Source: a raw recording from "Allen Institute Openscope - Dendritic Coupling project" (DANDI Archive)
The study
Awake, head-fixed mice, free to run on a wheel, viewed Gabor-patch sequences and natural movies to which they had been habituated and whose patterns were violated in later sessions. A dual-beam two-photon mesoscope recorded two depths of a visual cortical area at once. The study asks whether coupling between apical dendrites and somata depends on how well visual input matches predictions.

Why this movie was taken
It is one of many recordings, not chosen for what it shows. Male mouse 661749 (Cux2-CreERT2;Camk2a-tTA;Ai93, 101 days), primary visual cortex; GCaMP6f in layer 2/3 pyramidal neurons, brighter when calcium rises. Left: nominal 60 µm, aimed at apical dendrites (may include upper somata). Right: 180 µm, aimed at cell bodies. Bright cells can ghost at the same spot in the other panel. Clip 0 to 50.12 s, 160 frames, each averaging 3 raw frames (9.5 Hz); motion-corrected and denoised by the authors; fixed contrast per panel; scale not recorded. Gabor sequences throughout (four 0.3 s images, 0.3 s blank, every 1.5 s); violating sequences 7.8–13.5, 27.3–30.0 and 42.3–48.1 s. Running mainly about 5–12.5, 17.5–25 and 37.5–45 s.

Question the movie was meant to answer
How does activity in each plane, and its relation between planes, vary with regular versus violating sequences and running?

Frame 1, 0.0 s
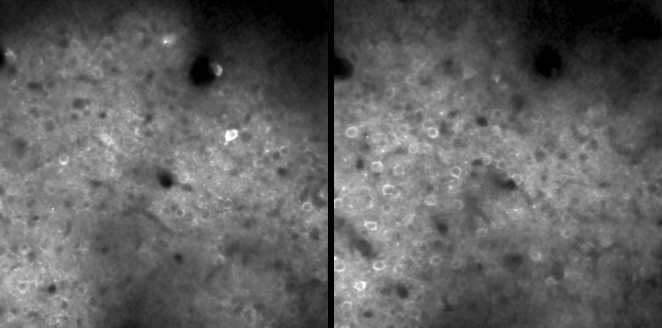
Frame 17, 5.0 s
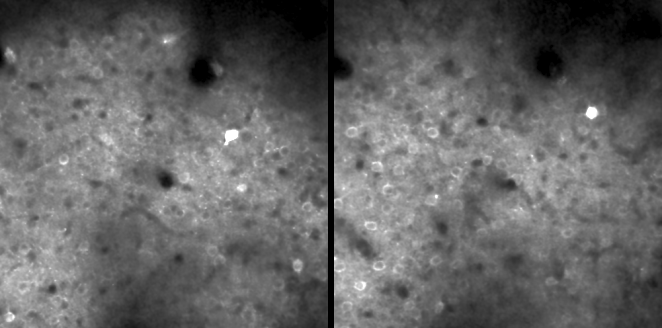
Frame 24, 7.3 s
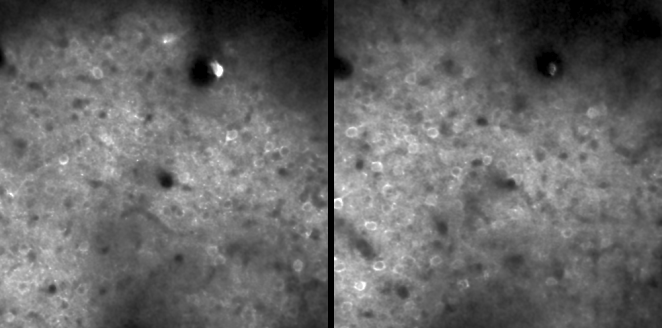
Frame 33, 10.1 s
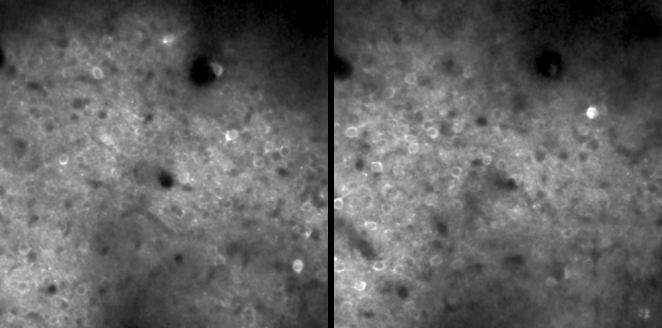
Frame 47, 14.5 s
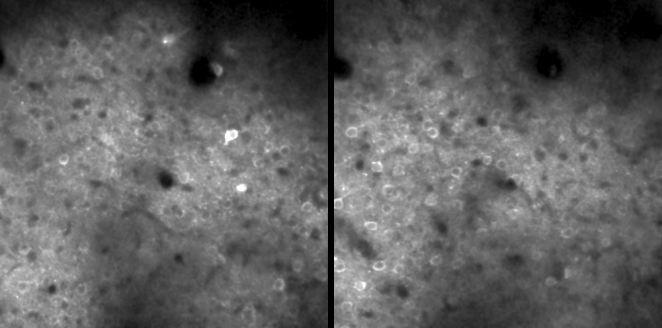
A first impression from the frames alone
Strongest bursts fall on about every third Gabor sequence (about 4.5 s). The notes list this cell's large events near 0.3, 5.0, 14.2, 18.9, 23.3, 27.7, 32.2, 36.9 and 50.1 s, with a partial one at 41.3 s. Successive gaps are about 4.4-4.7 s or twice that. Counting sequences from 0.3 s at 1.5 s spacing, all ten fall around the onset of a sequence whose index is a multiple of three; only the 9.3 and 45.3 s slots lack a clear burst. The main shallow volleys (14.2, 27.7, 32.2, 36.9 s) use the same slots, across regular and violating sequences and across rest and running. Weaker rises do occur in other cycles (24.9, 26.2, 33.7, 35.0, 47.0 s), and one saturating burst (42.9 s) breaks the pattern. Two rises start before stimulus onset (4.4 and 49.5 s), which simple visual drive does not explain. Possible causes are selectivity for an image property that happens to recur, recovery from adaptation or refractoriness lasting several cycles, or a slow cortical rhythm entrained by the stimulus. The pattern was found after the fact in one cell over 50 s, so chance must be tested.

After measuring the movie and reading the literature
One neuron often bursts every third picture sequence
In one mouse visual-cortex neuron, 8 of 10 strong calcium bursts fell on every third 1.5-second picture sequence for most of a 50-second clip, but the pattern faded at the end, was found in no other cell, and its cause cannot be tested with this clip.

What cannot be tested comes first: the orientation of each sequence, grey-screen periods and the rest of the session are not available, so the cause of this pattern is open. The claim covers one cell in one 50 s excerpt.

The movie has one very bright superficial neuron. Its soma saturates the display, so I used never-clipped pixels around it. Of 10 fresh strong bursts, 8 fall on sequences numbered in multiples of three; 2 of the 22 other sequences also have one. The autocorrelation rebounds at 4.4, 9 and 13.5 s and the spectrum peaks at 4.5 s. For this cell alone, chance orderings rarely do as well (p 0.0007-0.023 across 27 analysis variants).

Several measurements limit it. Correction for the 47 regions gives 0.03 or lower in the best window, but not in windows shifted by 0.15 s, nor in most shifted by 0.3 s, and nothing corrects for having picked the cell by eye. Keeping the cell's own intervals, the regularity is borderline. In the last eight sequences tested the slot advantage drops to 20, from 133-224 in every earlier window. Events off the slots are not significantly tied to sequence onset. The proposed joining cells are not established: one neighbour is correlated (r=0.52) and borderline for the rhythm (p=0.054), and the remaining shallow regions pooled show none. The deep patch that shares it is a likely ghost.

None of 270 regions in four other movies shows it, though the test recovers only 91 of 249 imposed patterns, so this absence is weak. Rebounds of similar size at other lags do occur there.

I first favoured an image-tuned cell with a lucky order of orientations. Simulating random draws of one in four produced this regularity in 0 of 5,000 runs: tuning may explain why the cell responds, not why every third time. The more economical reading is a short run of bursts with a preferred interval, noticed after the fact. A recovery process spanning several cycles, or a true 1:3 lock to the stimulus, remains possible but is not shown.

Residual movement, running and mean brightness do not explain it, and frame averaging has no 4.5 s period. The choice of excerpt could have produced it. No paper for this dandiset was found. The nearest paper opened, PMC10192216, uses the same kind of stimulus and plots individual sequences, without a three-sequence rhythm in the parts read.

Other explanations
1. Image-tuned cell (for example to mean orientation) with a lucky order of sequences, about 25%. For: overall 1.5 s component (p=0.0008), and orientation was random per sequence in the predecessor stimulus. Against, and it lowered my earlier estimate: with random draws of one in four, 0 of 5,000 simulated orders gave a period-3 preference this strong, and 0.02-0.14% gave one at any period 2-8. Tuning explains that the cell responds, not why every third. Orientation per sequence is not supplied, so this cannot be run.
2. Multi-cycle recovery or refractoriness giving a 1:3 response, about 14%. For: slots 12, 15, 18, 21 and 24 in a row. Against: bursts in adjacent sequences 15-16-17-18, and 42.9 s.
3. A repeating property in the actual 'rotate' order that only this cell prefers, about 8%. Against: three-sequence population correlations (0.058 here, 0.062 in the other 'rotate' movie) are part of a smooth decay from lag 1.
4. Local network rhythm, about 5%. For: one partner at r=0.52. Against: pooled shallow p=0.17.
5. Artefact, about 3%: shifts, brightness and running do not explain it. Averaging to 0.315 s and shrinking have no 4.5 s period of their own; the authors' denoising could smooth events but the undenoised raw data were not available to check. Clipping distorts peak heights of the soma, not of the halo. The excerpt is the real risk: 50 s from roughly 3,900 s can catch a chance run.

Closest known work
Nearest opened: PMC10192216, the predecessor OpenScope Gabor dataset. Same 1.5 s sequences and mouse visual cortex, with responses to individual sequences plotted; different animals, and no three-sequence lag in the passages read. Left as new: only a candidate 4.5 s regularity in one cell.
PMC10860604 (opened in part): same stimulus, somata and apical dendrites, mainly averaged over sequences; no rhythm found by keyword.
PMC8018737 (abstract only): 5 Hz oscillations to familiar stimuli in mouse V1; about 20 times faster, and not a fraction of the stimulus rate.
PMC5187367 (abstract only): subharmonics of 5 and 15 Hz flicker in human EEG with a model; same formal idea, but a population signal and fast flicker.
PMC13328066 (abstract only): half-harmonic synchronisation to flicker in humans; 1:2, population EEG.
PMC6974354 (abstract only): coupled soma and tuft calcium transients in V1 layer 5; no rhythm reported in the abstract.

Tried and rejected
Clipped soma as the amplitude measure (halo used; both reported). Motion, brightness and running. Deep 'second cell' with the rhythm (ghost). Population three-sequence effect. Matching the cell to the previous day's movie (failed). A badly centred patch in the first family-wise test (0.70), redone. My first draft said that the pattern survives correction and favoured random image tuning at 55%; window and decay variants made the correction unstable and the orientation simulation did not produce the regularity, so both were withdrawn.

